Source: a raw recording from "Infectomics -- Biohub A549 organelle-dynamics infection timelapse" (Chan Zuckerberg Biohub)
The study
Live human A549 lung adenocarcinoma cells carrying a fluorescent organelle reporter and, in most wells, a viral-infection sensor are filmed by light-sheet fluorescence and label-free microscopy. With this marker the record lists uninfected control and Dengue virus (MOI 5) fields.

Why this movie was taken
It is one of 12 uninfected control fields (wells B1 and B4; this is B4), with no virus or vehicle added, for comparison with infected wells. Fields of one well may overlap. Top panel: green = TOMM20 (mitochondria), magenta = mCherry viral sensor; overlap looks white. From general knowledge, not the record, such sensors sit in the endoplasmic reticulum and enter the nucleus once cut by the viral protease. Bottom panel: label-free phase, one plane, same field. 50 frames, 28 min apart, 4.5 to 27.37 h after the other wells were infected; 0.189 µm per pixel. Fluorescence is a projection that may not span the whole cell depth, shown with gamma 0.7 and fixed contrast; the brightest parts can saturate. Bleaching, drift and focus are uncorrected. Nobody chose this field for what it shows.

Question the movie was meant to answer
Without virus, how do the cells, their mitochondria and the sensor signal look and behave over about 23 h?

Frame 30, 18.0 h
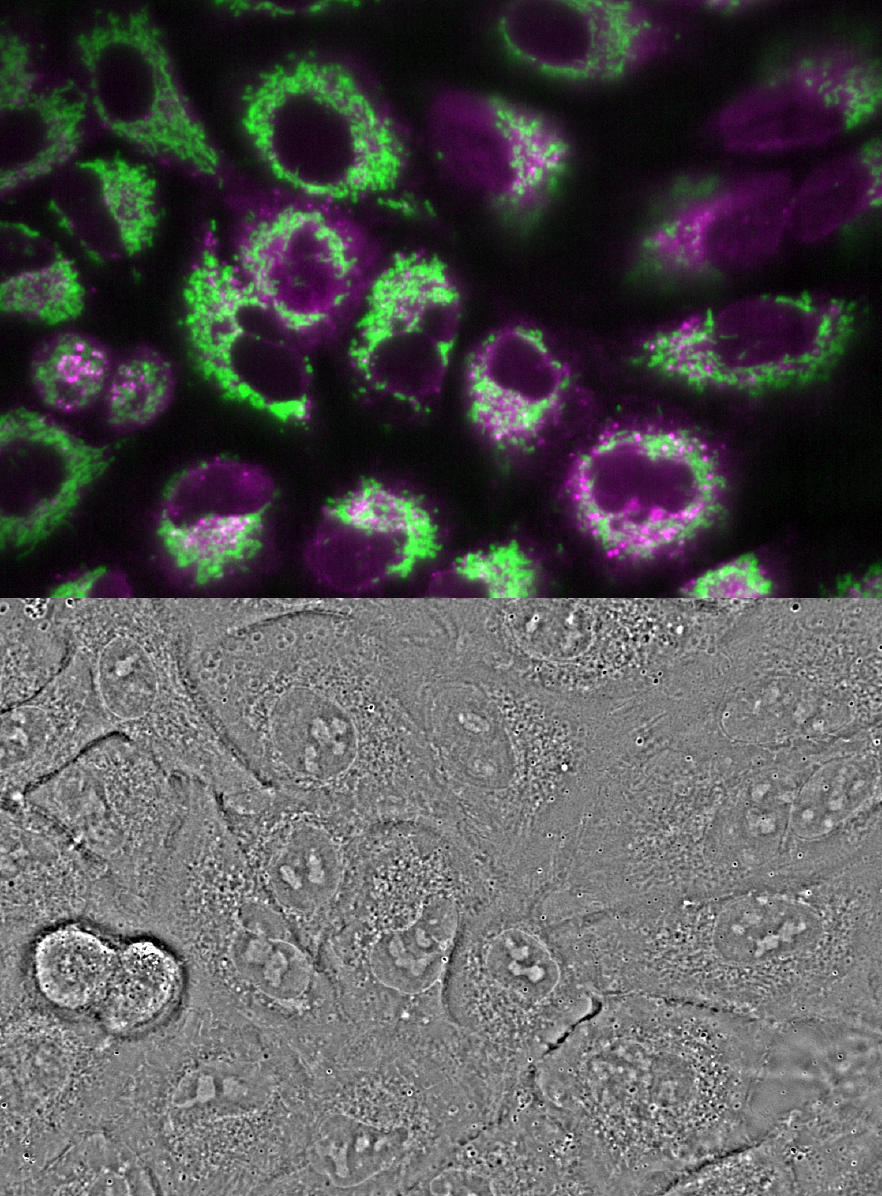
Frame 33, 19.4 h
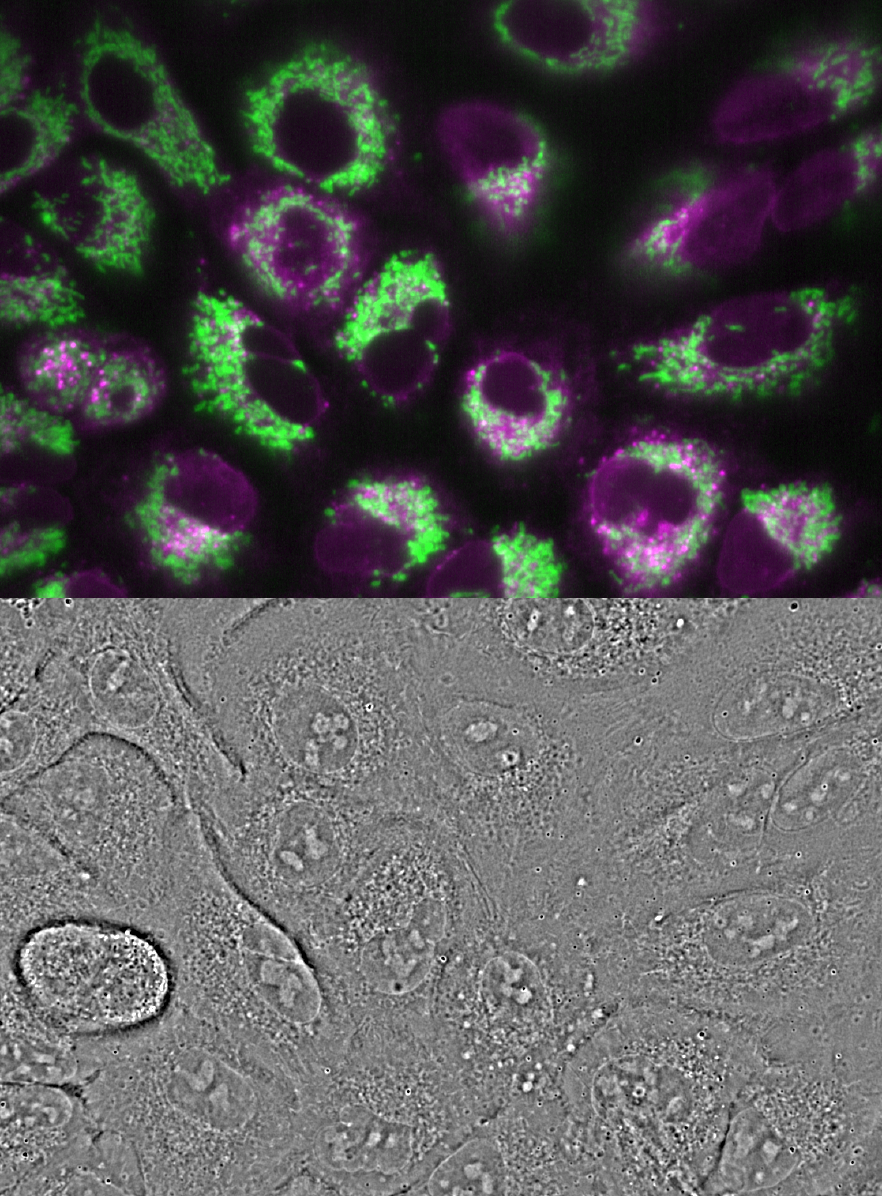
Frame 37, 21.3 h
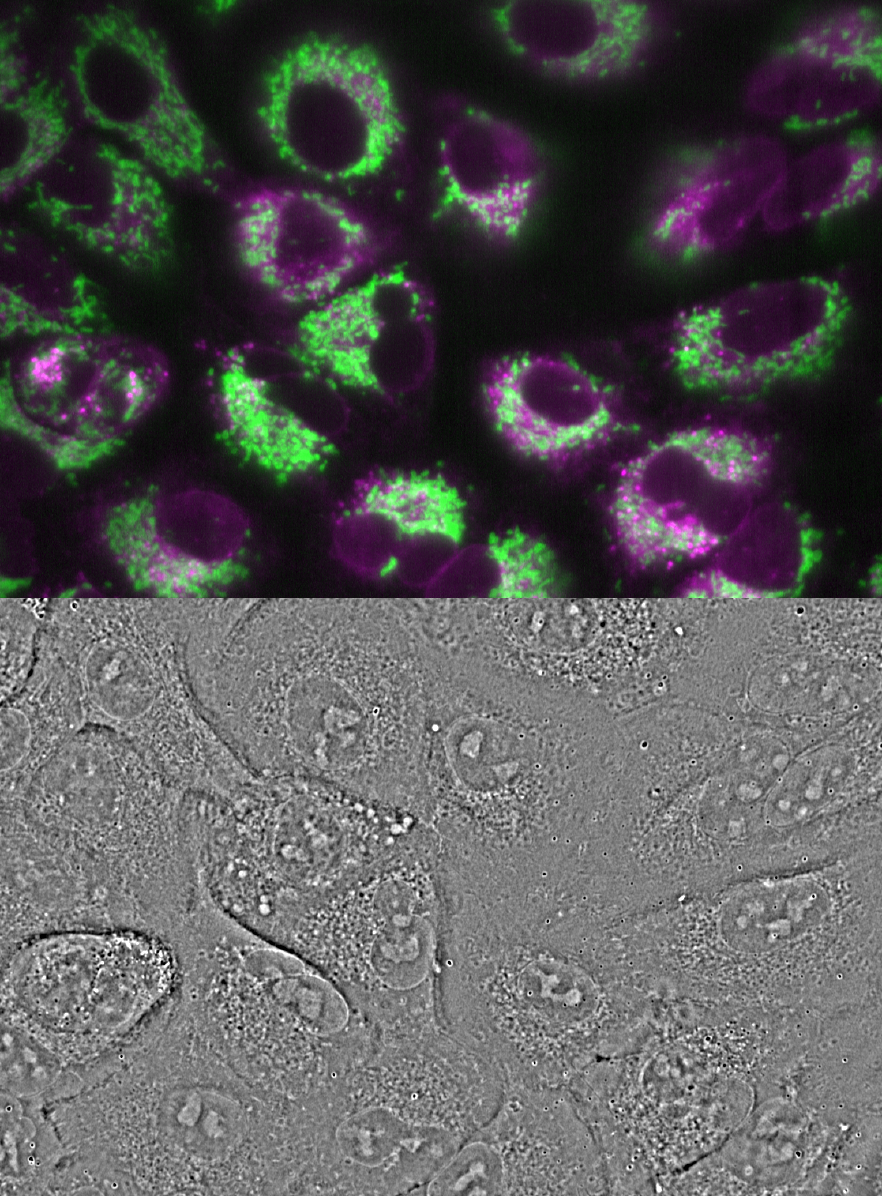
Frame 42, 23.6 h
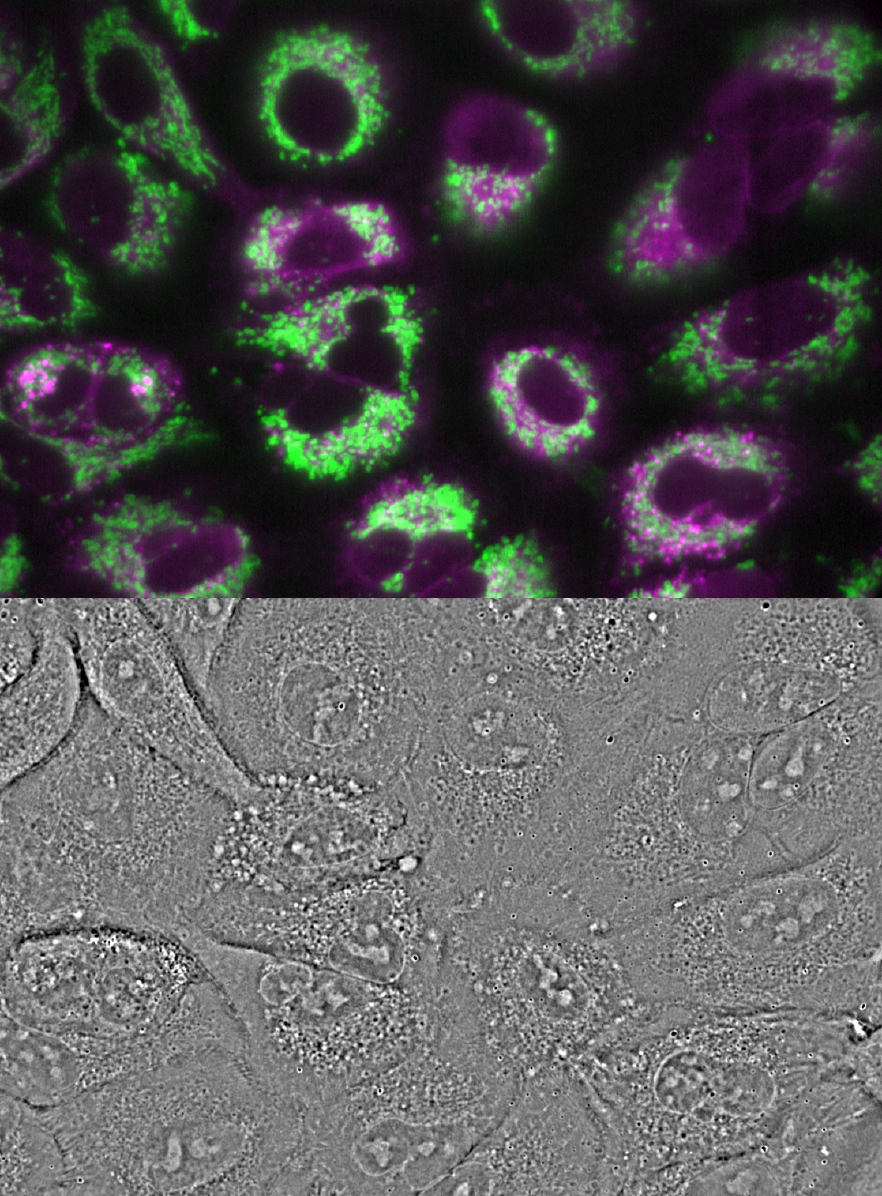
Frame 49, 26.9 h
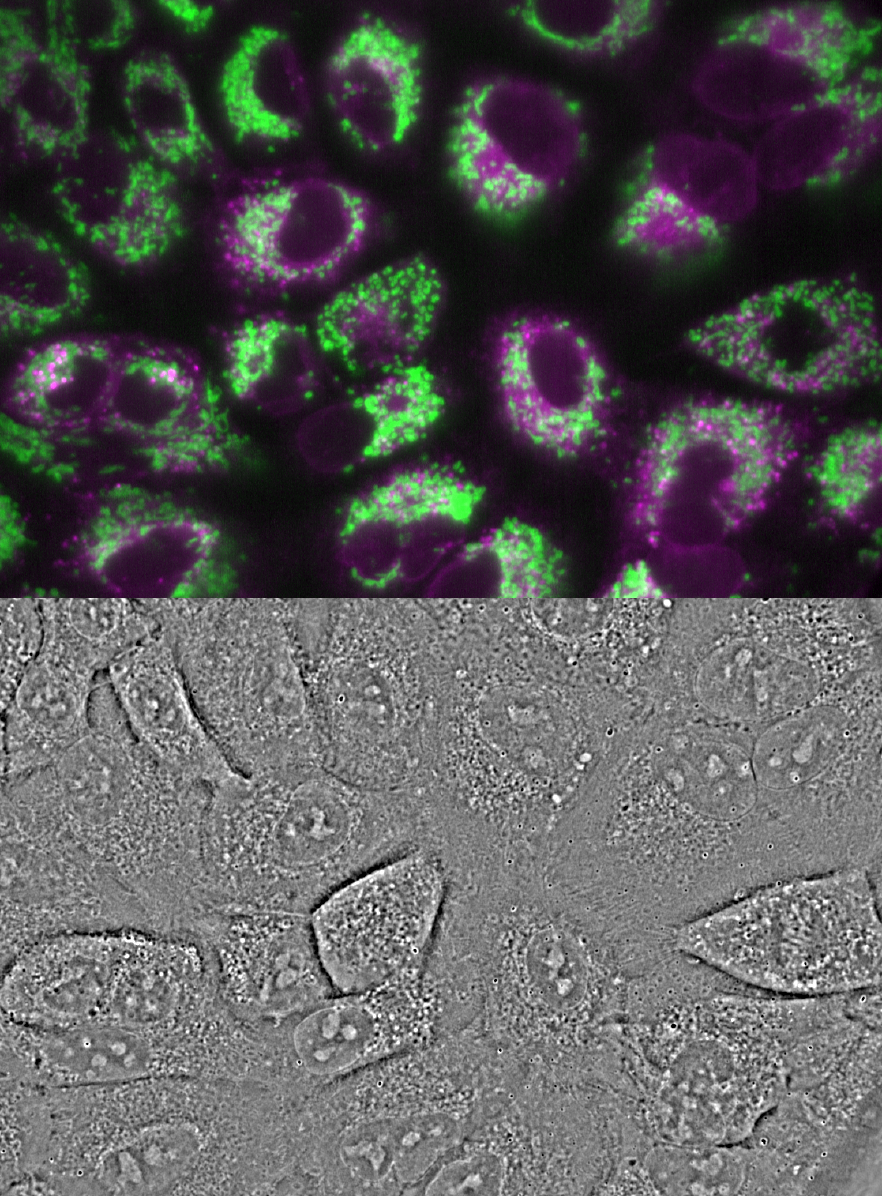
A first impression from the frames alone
Furrow ingresses, then regresses, probably making a binucleate cell without virus. Seen: the cell is a sphere at 17.1 h and two nearly separate rounded halves at 17.6 h. The cleft shallows by 18.5 h, is gone by 19.0 h, and the cell respreads slowly with two sensor-dim nuclei in one outline to the end. Known: late furrow regression follows chromatin bridges, weak midzone signalling or poor anchoring. Inference: this is a spontaneous cytokinesis failure, which matters because binucleation or cell fusion might otherwise be credited to infection. Tightly pressed daughters cannot be fully excluded.

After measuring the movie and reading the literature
Cell division reverses, leaving two nuclei, without virus
One uninfected lung cancer cell almost finished dividing, then its two halves came back under one outline and probably stayed together as a single cell with two nuclei for more than eight hours, a well-known accident of cell division.

The test that would settle this, a membrane seen in depth between the two nuclei, cannot be run on a projection and one phase plane, and the substitute test was inconclusive. What follows concerns one cell.

That cell, uninfected and at the left edge, has one nucleus before mitosis. It rounds at 17.1 h and at 17.6 h is cut almost in two. Half an hour later the neck is wider: halves separate at every threshold in frame 29 are joined in frame 30 with a waist 0.40-0.47 of the lobe width, and 0.72-0.87 in frame 31. By 19.0 h the outline looks convex. The ratio is noisy, dropping to 0.72-0.74 in frames 33-34 and reading 0.60-0.92 on the sphere. From about 21.8 h two round nuclei lie side by side in one outline to the end.

Is it one cell? A true pair in the same movie, separate at 5.0 h, rejoined in projection and looked like one cell in phase until about 9.6 h; a dark sensor gap opened by frames 8-12 and the daughters moved apart by frames 17-19. The present pair did not part in 9.8 h. Below its nuclei the sensor dip is slight or absent in 8 of 9 frames (0.79-1.24; 0.69 in the ninth). Above them it falls to 0.45 and 0.59 in two frames, as low as in the separating true pair (0.47-0.67), though puncta confound it; and the test missed a neighbour border at three of five positions. Phase lines in frames 31 and 33 also speak for a remaining membrane then. Duration and outline carry the reading. I put furrow regression at about 82% and pressed daughters at about 16%. The cause is untested.

Does it repeat? Not in five other movies, roughly 40 divisions scanned by eye. Binucleate-looking cells are present from the first frame in 3 of 5: one control field of B4, one control field of B1, whose cells appear to lack the sensor, and one Dengue field before its sensor turned nuclear. Their origin was not filmed, and infected and control rates were not compared.

The record has no paper and does not mention this. Nearest in print, untreated bronchial and mesothelial cells became binucleate in 0.92% and 7.19% of divisions through bridge regression (PMC5355243); in another line no binucleate cell was found among 232 untreated cells (PMC4910772). What is left as new is one more example in an A549 reporter line. Its use is practical: count controls before crediting binucleate cells to Dengue.

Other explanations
1. Two complete daughters pressed tightly or overlapping in depth, about 16%. For: phase lines in frames 31 and 33, the low sensor ratios above the nuclei, and the true pair that looked fused. Projection could hide an oblique membrane. Against: one outline to the end, no gap in 9.8 h, little or no dip below the nuclei in 8 of 9 frames. 2. Complete separation, then fusion, about 1-2%. For: the halves are split at all thresholds in frame 29. Against: a neck contact remains in phase. Not tested by a midbody label. 3. Spliced or repeated frames, drift or focus change, under 1%: 50 distinct frames, neighbours undisturbed. 4. Virus: the record lists this well as having no virus or vehicle.

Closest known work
Nearest: PMC5355243 (opened, passages): live imaging of human bronchial epithelial (HBEC) and mesothelial (MeT5A) cells; the cytoplasmic bridge regresses and gives binucleate cells, and untreated controls became binucleate in 0.92% (HBEC) and 7.19% (MeT5A) of mononucleate divisions. Differs: other cell lines, asbestos focus. Left as new: only a single example in an A549 reporter line, not a mechanism or rate. PMC4891019 (opened, passages): RPE-1 and LC-HK2 daughters re-merge after 3-7 h under chrysotile; later and induced. PMC5438690 (opened, passages): failed cytokinesis gives binucleate cells in spheroids, 2D cultures scored for comparison. PMC4910772 (opened, passages): no binucleate cells among 232 untreated MDA-435 cells, so the spontaneous event is not common in every line. PMC6199859 (opened, passages): polynucleated giant A549 cells after staurosporine, not in untreated cultures.

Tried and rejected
Whole-cell sensor segmentation merged the cell with its neighbour and was dropped for thresholded, opened masks, which themselves become unreliable from about frame 33. The sensor seam test was kept but counted as inconclusive: it misses three of five positions on a neighbour border, and the true pair gives 0.78-1.0 in frames 4-7. Candidate second regressions: a B4_001001 mitosis in frame 9 made two cells with a boundary; a Dengue pair born in frame 36 has a clear boundary to about frame 38 and later only separate nuclei and mitochondrial masses, its late phase border being unclear; a bottom-left Dengue pair with adjoining nuclei looks like separate cells by frame 12. One-outline appearance alone was not accepted, because the pair separated in frame 2 looked binucleate and then came apart. No rate of binucleation was computed: fields may overlap and counts are rough.

